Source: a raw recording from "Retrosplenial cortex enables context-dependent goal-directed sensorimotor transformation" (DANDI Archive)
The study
Thirsty head-fixed mice learn to lick for water within 1 s of a 3 ms single-whisker deflection, but only while one of two background noises plays (alternating every 20 trials); licking after a 10 ms tone is always rewarded. The authors ask how context changes cortical activity flow from sensation to movement.

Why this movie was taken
One of many sessions, not selected for content. Awake mouse RD049, left dorsal cortex through cleared skull. GCaMP6f, layer 2/3 excitatory neurons (line inferred): brighter means more population calcium; no single cells. One dF/F panel, each pixel's 25th percentile subtracted, -2.6% black to +6.4% white; no haemodynamic, motion or bleaching correction, so blood volume and movement also count. 200 frames, 15 raw frames averaged each (0.15 s), 0-29.85 s; 27.8 µm pixels, enlarged 2x. Anterior right, lateral up, midline at bottom; top right is outside brain. Approximate atlas positions (x,y %): whisker S1 36,42; S2 34,26; auditory 26,18; tongue/jaw S1 61,41, M1 74,52; anterolateral motor 80,66; whisker M1/M2 70,81; retrosplenial 43,90. Brown noise (whisker unrewarded). Whisker 2.9 s (lick ~3.4) and 9.6 s (~10.1), no water; tone 20.4 s (~20.9), water. Other movements unlisted.

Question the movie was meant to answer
Does cortical fluorescence change around whisker, tone and licking events, where and when?

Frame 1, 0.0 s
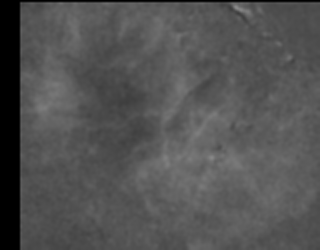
Layer 2/3 excitatory neurons across the left dorsal cortex carry GCaMP6f, which brightens when spiking lets calcium in, so each pixel sums cell bodies and neuropil from many neurons. In the mouse, a whisker deflection normally reaches the opposite whisker S1 through brainstem and thalamus within tens of milliseconds, then S2 and whisker motor cortex. Tones reach auditory cortex, and licking involves anterolateral motor and tongue/jaw areas. The experiment asks how far whisker activity travels toward these motor areas when context makes the same touch worthless, as brown noise does here, whereas the tone always earns water. With 0.15 s per frame, the order of the earliest steps will be blurred.

Before any listed stimulus, the cortex is close to its low-activity baseline, with no area strongly active. Whisker S1 and neighbouring S2 are among the dimmest regions, so their populations are probably quiet. A posterior patch behind whisker S1, probably visual cortex, is modestly brighter, as is a faint, broad area of medial cortex between whisker S1 and the whisker motor areas; these may be ongoing spontaneous activity. The thin branching lines are blood vessels, whose paired light and dark edges suggest slight brain movement or changes in vessel diameter rather than neuronal calcium.

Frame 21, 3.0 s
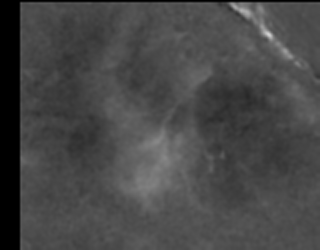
Spontaneous activity dominates this interval, but whisker S1 shows a small, brief rise as the touch arrives. Frontal motor cortex, around tongue/jaw M1 and anterolateral motor cortex, brightens first and peaks near 0.9 s. S2 then forms a compact focus at about 1.35 s, followed by a brief focus near tongue/jaw cortex at 1.5 s. No listed event explains these, though unlisted whisker or orofacial movement could.

By 3.0 s the tongue/jaw areas have fallen well below their earlier level. This decline is under way by 2.0-2.5 s, so the touch did not start it. Reduced spiking is possible, as is blood volume rising after the earlier activity and absorbing fluorescence.

Medial cortex, probably limb/trunk S1 and neighbouring parietal cortex, has the clearest regional signal. It was already active before the touch, with its focus farther forward, suggesting ongoing movement or state-related activity.

In the first full frame after the 2.9 s touch, whisker S1 gains about 0.4% over its surroundings while the cortex as a whole dims, and S2 gains less. The place and speed fit the focal whisker S1 and S2 responses known from a related whisker-to-lick task (PMC8285666), although a single rise this small is only just above ongoing fluctuations. The bright rim at the brain's edge suggests brain movement, and anterolateral motor cortex shows no clear recruitment before the lick.

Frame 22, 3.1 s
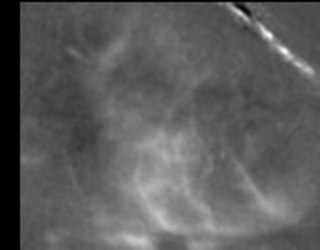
Medial cortex brightens abruptly within one 0.15 s step, after the whisker touch and before the lick at about 3.4 s. The rise adds to the limb/trunk patch, runs along the midline toward retrosplenial cortex, and reaches medial frontal cortex near and anterior to whisker M1/M2. A GCaMP6f transient can rise this fast, and the diffuse part may be population activity linked to a body or whisker movement, to arousal or to the touch itself. One trial cannot separate these.

Much of the increase, however, follows branching vessels converging on the midline, while the midline and brain edge show sharp bright-dark pairs. The brain has therefore probably shifted, perhaps because the mouse moved. Calcium-insensitive GFP mice in the same task show the same vessel-and-midline brightening around licks, so this part need not be neuronal.

Whisker S1 keeps its slight excess over the surrounding cortex, and S2 reaches about 0.5% above its own surroundings, so the small touch-time response probably now includes S2. Both are far weaker than the medial surge. Tongue/jaw cortex and most of anterolateral motor cortex remain dim, so lick-related recruitment is not yet evident.

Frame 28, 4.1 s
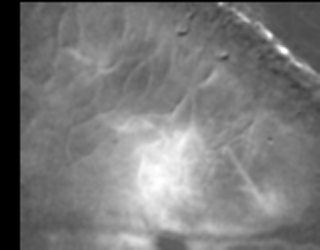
Limb/trunk S1 populations become strongly active about half a second after the unrewarded lick. Their patch is moderate through 3.8 s, brightens abruptly by 3.9 s, strongest anterolaterally, and by 4.1 s its peak has moved back and toward the midline. This probably reflects limb or trunk movement with its sensory feedback, perhaps a posture change once no water arrives, though movement was not recorded here. Signal also rises weakly across most of the cortex, consistent with arousal or movement, although sharper vessel outlines and the shifting brain edge show that tissue motion contributes.

Around the lick, a small focus lateral to tongue/jaw S1 appears by 3.3 s and fades after 3.6 s. It may be orofacial sensory cortex engaged by mouth movement. Tongue/jaw M1 and anterolateral motor cortex show no comparable focus, while the midline signal peaks near 3.5 s and then weakens. Whisker S1 and S2 lose their slight excess over neighbouring cortex by 3.3 s, so any touch response lasted only about 0.3 s. A bright strip at the medial border of whisker S1 arrives over 1 s after the touch, too late for a direct response.

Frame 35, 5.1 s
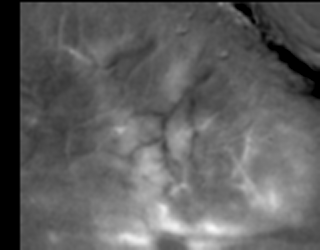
Limb/trunk S1 activity eases to about 4.5 s, then a second, wider burst at 4.65 s recruits limb/trunk, midline and medial frontal cortex, with weaker spread into anterolateral motor cortex. No stimulus or lick is listed here, so an unlisted body movement with arousal is the likeliest cause. The brain edge flips from bright to dark in the same step, so the brain has shifted and the burst's size is uncertain.

A brief rise around auditory cortex at 4.5 s precedes it, perhaps from self-made sound. From 4.65 s a compact focus beside tongue/jaw S1 suggests orofacial sensory input.

Limb/trunk signal halves between 4.8 and 4.95 s, while medial frontal and midline areas stay brighter. An arterial tree starts to darken near 4.65 s and by 5.1 s its branches cross the limb/trunk patch. That is 0.7-1.2 s after the burst at 3.9 s, close to the roughly 0.6 s onset of arteriole dilation after locomotion begins in awake mouse limb cortex (PMC7556878). Active neurons probably drove this dilation, with haemoglobin absorbing more light, so the drop may overstate the fall in spiking.

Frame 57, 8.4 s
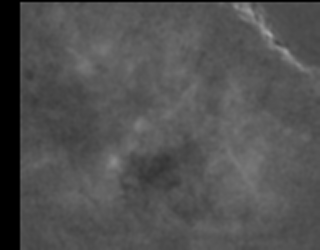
Limb/trunk S1 populations stay active through further bursts, the largest near 6.4 s, until about 7.5 s, then the cortex quietens within about 0.4 s. Their patch changes shape between bursts, spreading forward and laterally at 6.8 s, so part of it is probably real population activity. No stimulus or lick is listed here; sustained body movement or an altered posture that then ends is the likeliest cause.

Arteries over limb/trunk and tongue/jaw S1 stay dark through these bursts, deepest at about 5.3-6.5 s, then lighten gradually to near tissue level by 7.5 s. They stay dark at 6.6 s, when the brain edge is briefly near neutral, and fade by 7.35 s while the edge is still strongly shifted. Sustained dilation that then recovers therefore fits better than displacement. The midline band and medial frontal focus behave differently: they collapse at 7.5-7.8 s together with the edge, so much of their brightness was probably displacement.

Around auditory cortex and S2, a weak patch outlasts the collapse at 7.8 s, then fades. By 8.4 s limb/trunk cortex is darker than its surroundings, from reduced spiking or lingering blood absorption. Motor areas are now near baseline before the next touch.

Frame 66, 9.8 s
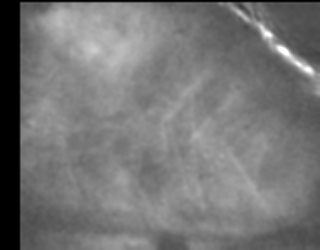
Auditory cortex and adjoining S2 become the most active region by 9.8 s, after the second touch and before the lick at about 10.1 s, and whisker S1 joins them. In the first full frame after touch onset, whisker S1 rises by about 1.5%, twice the cortex-wide rise, and gains roughly 0.5% over its immediate surroundings. A second focus lies in S2. This repeats the smaller rise after the first touch, so a touch-evoked response in whisker S1 and S2 is likely. The brightest signal nevertheless lies nearer the approximate auditory position, where sound from the stimulator or the mouse's own movement could contribute.

The broader rise starts before the touch: limb/trunk S1 is darkest around 8.7-9.0 s and recovering by 9.3 s, when frontal and lateral populations are already slightly brighter. By 9.6 s, around touch onset, most of the cortex has brightened, probably through arousal or a starting movement, so the touch cannot explain all of it.

Medial frontal populations join this rise but gain little by 9.8 s, and tongue/jaw M1 and anterolateral motor cortex show no distinct pre-lick focus. The abruptly brighter brain edge and the midline bands indicate displacement, although the broad lateral patch does not simply follow vessel outlines and is probably partly neuronal.

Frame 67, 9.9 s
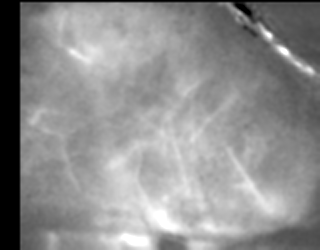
Medial cortex brightens abruptly within one 0.15 s step, about 0.3 s after the touch and just before the lick at about 10.1 s. The first touch was followed by a similar medial surge at nearly the same delay, so the touch may be triggering a repeatable body, whisker or early licking movement, though two trials are weak evidence.

Much of the surge is probably displacement: the strongest signal lies on vessels converging at the midline and on a straight vessel in medial frontal cortex, and the brain edge gains a sharp dark segment. A softer rise between vessels, around limb/trunk S1 and in medial frontal cortex, could be neuronal activity linked to movement or arousal. The centre of the limb/trunk patch stays comparatively dim.

The broad auditory/S2 activity persists, but its peak is now a thin vessel-like streak, so the auditory part of the 9.8 s rise may have been partly displacement. Whisker S1 is brighter still in absolute terms but no longer stands out from its surroundings, so its touch-time focus was brief or is now swamped by the wider surge. Tongue/jaw M1 and anterolateral motor cortex still show no distinct focus.

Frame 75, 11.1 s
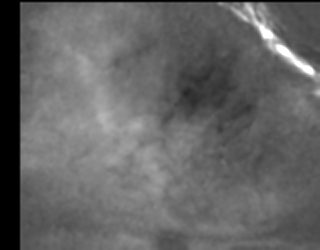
Limb/trunk S1 and adjoining parietal populations become the clearest active region about half a second after the unrewarded lick, much as after the first lick. The widespread surge peaks around the lick at 10.1 s and partly fades by 10.5 s. Two compact patches then stand out near 10.7 s, when the brain edge is nearly neutral, so displacement alone is unlikely to explain them, although the midline still holds about half its peak. Body movement or a posture change after no water arrives is a guess, and the bursts at 4.7 and 6.4 s had no listed lick, so the link to failed licks is weak.

From 10.8 s posterior and lateral cortex brightens again as a whole, with whisker S1, S2 and auditory cortex all near 3%, almost their level after the touch. This is over 1 s late and too broad for a direct touch response; renewed movement or arousal is more likely.

Tongue/jaw S1 darkens from 10.7 s and is the dimmest area by 11.1 s. Spiking may have fallen, or blood volume may have risen after orofacial activity; only a weak lateral brightening at 10.4 s hints at such activity. Tongue/jaw M1 and anterolateral motor cortex show no distinct lick-related focus. By 11.1 s the patches have mostly subsided.

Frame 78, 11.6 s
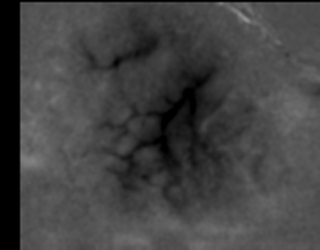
Arteries supplying somatosensory cortex probably dilate over this interval, and blood now shapes the signal more than calcium does. A trunk at tongue/jaw S1 darkens first, at 11.3 s. By 11.4 s its branches into limb/trunk S1 stand out, and all deepen and widen through 11.6 s, as does a separate vessel near S2 and whisker S1. Vessels darken without bright partners while the brain edge returns toward neutral, so displacement is an unlikely main cause. The delay, just over 1 s after the surge at the lick, fits neurovascular coupling: active neurons and glia relax arteriolar smooth muscle, and the added haemoglobin absorbs light. Calcium-insensitive GFP mice in the same task show similar dark arterial trees about 1-1.5 s after licks, so no fall in calcium is needed.

Tissue between branches dims too, from falling spiking, blood in smaller vessels, or both. The tongue/jaw darkening at 11.1 s was therefore probably an early sign of this response, which involves the same arterial tree that was dark at 5-7 s.

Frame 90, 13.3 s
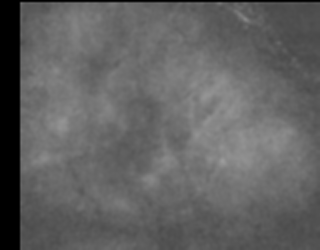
The arterial response recedes as excitatory populations become active again, first in frontal motor cortex and then more widely. The feeding trunk and branches narrow from 11.8 s, while tissue around limb/trunk S1 stays dark through 12.4 s. Blood passing from arteries into smaller vessels could explain that order, as could low spiking. By 12.8 s the artery tree is nearly gone, so dilation can reverse within about a second here.

Tongue/jaw M1 and anterolateral motor cortex brighten from 12.4 s, their clearest frontal activation since the opening second, then whisker M1/M2 joins by 13.1 s. A patch near auditory cortex appears at 13.1 s. By 13.3 s the frontal rise is still growing, but posterior cortex has been catching up for half a second, so the front-to-back contrast has shrunk. The brain edge stays steady, arguing against displacement. No stimulus or lick is listed, so spontaneous activity or an unlisted movement is likely, although clearing blood also raises the signal and may partly create the apparent front-to-back spread.

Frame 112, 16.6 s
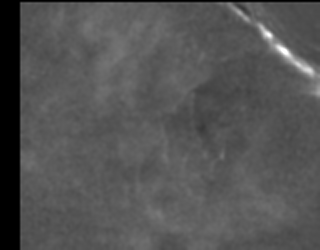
The frontal-led wave peaks at 13.5 s, with patches in S2 as well as tongue/jaw M1 and anterolateral motor cortex, and then motor and sensory populations quieten before activating again with no listed event. The frontal rise shrinks to a patch near tongue/jaw M1 and anterolateral motor cortex at 14.0 s and is gone by 14.4 s. A compact focus just medial to tongue/jaw S1, perhaps forelimb cortex, appears at about 14.6 s, weakens at 15.0 s and returns from 15.3 s. By 15.6 s it is joined by patches lateral to tongue/jaw S1, near tongue/jaw M1 and in posterior cortex.

By 16.1 s activity centres on limb/trunk S1 while frontal areas dim. The brain edge brightens, so an unlisted body movement with sensory feedback is likely, though displacement adds signal. Limb/trunk activation clearly needs no failed lick.

By 16.6 s the patch has faded. An area just medial to tongue/jaw S1 is slightly dim, but the arterial trunk is no darker than its surroundings, so reduced spiking explains this as well as dilation does. The brain edge jumps again and S2 brightens in the same frame, with no touch listed, so S2 can become active without a listed stimulus.

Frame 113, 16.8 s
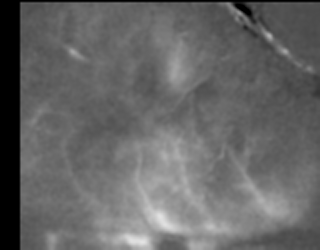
Medial cortex surges again within one 0.15 s step, with no listed touch, tone or lick. The broad rise spans limb/trunk S1, the midline and medial frontal cortex in front of whisker M1/M2. An unlisted body or face movement with arousal is the likeliest cause. This weakens my 9.9 s suggestion that touch triggers the medial surge, since much the same pattern can arise without one.

Much of the signal is displacement: it peaks along vessels converging on the midline and a straight vessel into medial frontal cortex, while the brain edge thins and gains a black segment. The softer brightening between vessels in limb/trunk S1 may be neuronal.

A compact focus lateral and posterior to tongue/jaw S1 is less vessel-like, so orofacial sensory neurons probably contribute. The thin streak near auditory cortex looks vascular. Tongue/jaw M1 shows no focus, and whisker S1 gains nothing over its surroundings either now or in the preceding frame, unlike after the two touches. That contrast supports a real, if small, touch response there. The dim area medial to tongue/jaw S1 is largely gone, so a dilation has not been shown.

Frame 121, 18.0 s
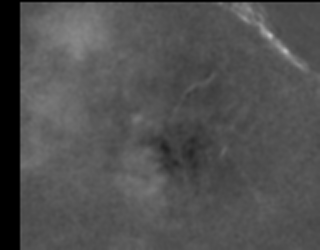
Limb/trunk S1 populations carry this burst after the medial surge fades, supporting a real neuronal part beneath the displacement. The orofacial focus peaks at 17.0 s and is nearly gone by 17.4 s. Limb/trunk activity intensifies from 17.2 s, and its strongest point shifts from the front of the patch to a compact posterior focus by 17.4-17.6 s. That focus outlasts the midline bands and most vessel outlines, so displacement alone is unlikely. An unlisted movement engaging face, then limb or trunk, is a plausible cause.

As this activity declines, a broad patch near and posterolateral to auditory cortex grows from 17.4 s, is clearest at 17.9 s and then weakens. The tone has not played, so self-made sound or spontaneous activity is possible.

By 17.9-18.0 s, branching dark areas open in front of the remaining limb/trunk patch, where activity was strong earlier. The roughly 1 s lag suggests arterial dilation again, so this dimming may overstate the fall in spiking.

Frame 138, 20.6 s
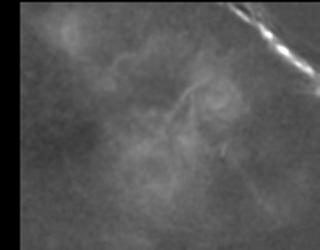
Arterial dilation probably peaks near 18.5 s, darkening limb/trunk S1 and tongue/jaw S1 about 1 s after the burst. The dark branches fade by 19.6 s while the brain edge stays steady, so blood fits better than displacement, though reduced spiking may add to it.

Populations around whisker M1/M2 brighten as limb/trunk S1 darkens. From 18.9 s activity also spreads over lateral face cortex, from S2 and the front of whisker S1 to tongue/jaw S1 by 19.2-19.6 s. With no stimulus listed, self-generated whisker or face movement is likely.

By 20.1 s, still before the tone, S2, auditory and limb/trunk areas are already active. By 20.6 s the S2 focus has faded, while a patch posterolateral to auditory cortex persists; it may include a tone response but cannot be credited to the tone alone. Tongue/jaw S1 and limb/trunk S1 brighten before the listed lick, perhaps from early mouth or body movement, though the edge jump shows displacement too. Anterolateral motor cortex shows no clear focus.

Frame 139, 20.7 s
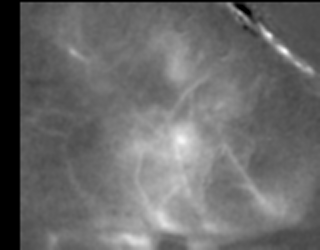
Medial cortex surges again within one 0.15 s step, about 0.3 s after the tone and just before the listed lick. Similar surges followed both touches at nearly this delay, and one came unprompted at 16.8 s, so the shared cause is probably a stereotyped movement with arousal, perhaps the start of licking, rather than touch or sound itself. The vessels converging on the midline, the straight medial frontal vessel and the darkened brain edge again show displacement.

A compact focus medial and posterior to tongue/jaw S1, probably forelimb cortex, is now the strongest spot away from the midline. Its broad halo extends beyond the vessel running through it, so limb sensorimotor neurons probably contribute. The orofacial patch lateral and posterior to tongue/jaw S1 also reappears, fitting face or jaw movement.

The patch near auditory cortex has weakened, leaving a vessel-like streak, so a tone response remains unproven. Tongue/jaw M1 and anterolateral motor cortex show no distinct pre-lick focus, even on this rewarded trial.

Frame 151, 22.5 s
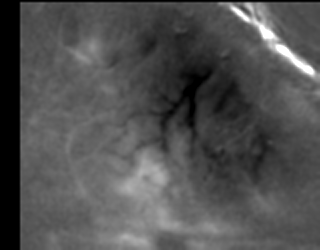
Tongue/jaw S1 forms its first compact focus at a listed lick at about 21.15 s, within 0.3 s of the rewarded one. Its signal rises by about 2.3% in a single 0.15 s step, together with tongue/jaw M1 (about 2.1%), a patch medial to it and, more weakly, anterolateral motor cortex. Tongue contact with water and continued licking are plausible causes. Displacement contributes around it but is an unlikely source of the focus, because the brain edge was already dark before it and stays dark until 21.8 s, whereas the focus has halved by 21.3 s and largely gone by 21.45 s.

Limb/trunk S1 then bursts at 21.9 s, about 1 s after the lick, and activity spreads posteriorly by 22.2 s. This lick earned water, so such bursts do not depend on a missing reward.

Arteries supplying face cortex probably dilate next. The trunk darkens by 22.2 s, and by 22.5 s its branches and tissue around tongue/jaw S1 and M1 are deeply dark, while the edge hardly changes. The roughly 1 s lag fits neurovascular coupling, but this dimming may hide continued licking-related spiking.

A small patch near auditory cortex at 22.5 s comes too late for a direct tone response.

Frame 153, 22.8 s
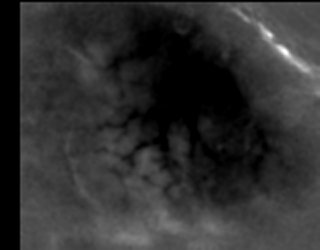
Blood volume probably surges through the arterial territory of face cortex, in the strongest vascular response so far. The trunk at tongue/jaw S1 swells by 22.6 s, and by 22.8 s it has merged with the surrounding tissue into one dark area covering tongue/jaw S1 and lateral face cortex and extending toward M1. Darkening also runs outward, into finer branches around whisker S1, limb/trunk S1 and S2. This trunk-to-tissue order fits dilating arteries filling smaller vessels, where haemoglobin absorbs light. The tongue/jaw focus came about 1.5 s earlier, so continued licking for water may explain the greater size, perhaps with arousal.

Limb/trunk S1 holds its brightness until 22.6 s, then drops by 22.8 s as dark branches cut across it; falling calcium and arriving blood both probably contribute. The brain edge dims in the same step, so slight movement is possible but cannot explain the filled territory. With the core at the display's floor, tongue/jaw spiking cannot be judged.

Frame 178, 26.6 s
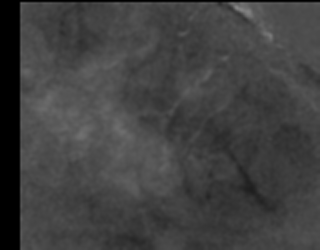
The arterial response first deepens to a cortex-wide low at about 23.0-23.1 s, then reverses over 1-2 s, and excitatory activity becomes visible again. At its depth even whisker S1, S2 and limb/trunk S1 sit near -2%, while midline cortex is least affected; with so much absorption, spiking cannot be read. By 23.4 s tissue in front of and lateral to the trunk is clearing, while the trunk and the area in front of limb/trunk S1 stay dark. By 24.0 s only thin branches remain, so smaller vessels seem to empty before the artery narrows, although recovering calcium would also brighten the tissue.

Limb/trunk S1 forms a compact focus at 24.0 s. By 24.6 s the rise is cortex-wide, with small patches near auditory cortex, in and around whisker S1, in posterior cortex and beside tongue/jaw S1. These do not follow vessels, so local populations probably contribute; whisker S1 activity without a listed touch suggests self-generated whisking or spontaneous firing.

After a lull at 25.4 s, a band spans limb/trunk to tongue/jaw S1 at 25.9 s, then activity favours posterior and limb/trunk cortex by 26.6 s. The trunk's bright course could mean constriction, but the dark medial frontal vessel and shifted edge suggest displacement too.

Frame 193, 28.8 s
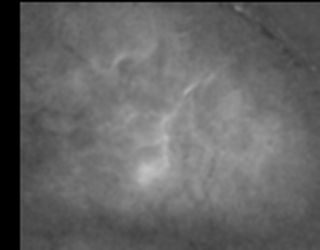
Limb/trunk S1 fires one of its clearest bursts, then most of the cortex brightens as the arteries probably constrict. A small focus lateral to tongue/jaw S1 at 27.0 s precedes the burst, which builds from 27.3 s, peaks at about 4% near 27.5 s, smaller than the bursts at 4 and 22 s, and collapses by 28.1 s. A patch near auditory cortex and S2 accompanies it. With no listed event, face-then-limb movement is likely. The bright brain edge shows displacement, but the broad patch does not follow vessels.

From 28.1 s frontal motor cortex, including around tongue/jaw M1, and then lateral cortex brighten, while the midline stays dim; limb/trunk S1 forms a new compact focus by 28.8 s.

The arterial tree now shines ever brighter than surrounding tissue while the edge barely changes, supporting constriction. Less haemoglobin could also produce much of the widespread rise: in a calcium-insensitive GFP mouse from this study the whole cortex brightens by over 2% within half a second, arteries brightest. The compact limb/trunk focus is the safer sign of spiking. No dilation is visible about 1 s after this burst, so the earlier lag is not a fixed rule; arousal or slow vasomotion may also set arterial tone.

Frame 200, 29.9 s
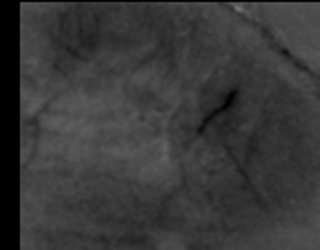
The widespread brightening peaks near 29.1 s and then collapses across the cortex, with no listed event. As the compact limb/trunk S1 focus fades into a broader patch, frontal motor cortex and a lateral area around S2 brighten until 29.1 s. By 29.4 s the frontal and lateral areas have dimmed most, leaving limb/trunk and posterior cortex relatively brighter; only a weak posterior and limb/trunk remainder persists at 29.9 s. A cortex-wide drop in spiking could fall this fast, since GFP6-type calcium sensors such as GCaMP6f decay within a few hundred milliseconds.

Blood could account for much of the rise and fall, because GFP mice without a calcium signal show swings at least as large. The arterial tree is brightest at 28.95 s and fades toward tissue level from 29.4 s, consistent with its constriction relaxing. By about 29.3 s a separate vessel between tongue/jaw S1 and M1 begins to darken, and it widens steadily through 29.9 s without a bright partner, suggesting dilation that supplies frontal cortex. The brain edge also darkens slightly, and the straight medial frontal vessel reappears, so displacement contributes. Late darkening near auditory cortex could likewise reflect blood or reduced spiking.

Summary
Layer 2/3 excitatory populations across the left dorsal cortex fire in bursts that mostly follow the animal's own state and probable movements, with a small response to touch. Spiking admits calcium and brightens GCaMP6f, while blood volume and brain displacement also alter the signal. Whisker S1, with S2, rises briefly against its surroundings in the first full frame after each touch (3.0 and 9.8 s). Medial cortex surges within one frame at 3.1 s, 9.9 s and 20.7 s, about 0.3 s after each stimulus and just before each lick, but also at 16.8 s with no listed event. Sharp vessels and brain-edge shifts show that displacement inflates these surges. Limb/trunk S1 bursts near 4 s, 4.7 s, 6.4 s, 10.7 s, 17.5 s, 21.9 s and 27.5 s, probably through limb or trunk movement and its feedback. Arteries probably dilate at 4.7-7.4 s, 11.3-11.6 s, near 18.5 s and, most strongly, from 22.2 s to a low at 23.0 s after the rewarded lick, so absorbing blood masks calcium. Frontal motor cortex brightens without listed events at 0.9 s, 12.4-13.5 s and 28.1-29.1 s, the last while arteries probably constrict. By 29.9 s most areas are dim again.

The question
Partly. Whisker S1 gains about 0.4-0.5% over neighbouring cortex after both touches, two of its three largest local steps in 30 s, but not after the tone or with the unprompted surge; S2 also rises, though it can do so without touch. Much larger changes surround all three trials in medial and limb/trunk cortex (3.1, 9.9 and 20.7 s, then 4.1, 10.7 and 21.9 s), but similar ones occur without listed events (16.8-17.6 s). The auditory rise at 9.8 s began before the touch, and the patch at 20.6 s was partly present before the tone, so neither is a proven sound response. Tongue/jaw M1 and anterolateral motor cortex show no clear pre-lick focus. Tongue/jaw S1 and M1 brighten sharply at 21.15 s, just after the rewarded lick. One block, three trials and 0.15 s frames cannot test context or activity flow.

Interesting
1. Arterial darkening in face cortex starts in the trunk and then fills branches and tissue (22.2-22.8 s), and tissue clears first (23.4-24.0 s). This could be dilation conducted along the artery, which travels at about 4 mm/s in awake mice (PMC12337775), then filling of smaller vessels. Similar dark trees in calcium-insensitive GFP mice make a blood contribution fairly certain, the mechanism less so. Interleaved 405 nm or green reflectance imaging, with vessel diameter measured by two-photon microscopy, would test it.

2. The 27.5 s limb/trunk burst shows no dilation about 1 s later; instead the arterial tree brightens (28.1-29.0 s), suggesting constriction. Arousal or slow vasomotion may override local coupling, and blood loss could cause much of the cortex-wide rise. Confidence is low, because displacement and rising calcium overlap. Pupil tracking with haemodynamic imaging over many bursts would help.

3. Limb/trunk S1 bursts recur about 0.5-1 s after medial surges, whether licks are rewarded, unrewarded or unlisted. A stereotyped face-then-body movement could drive both. The recurrence is moderately certain, the cause a guess. Face and paw video aligned to motion-corrected fluorescence could test it, with reversible paw anaesthesia to reduce feedback.

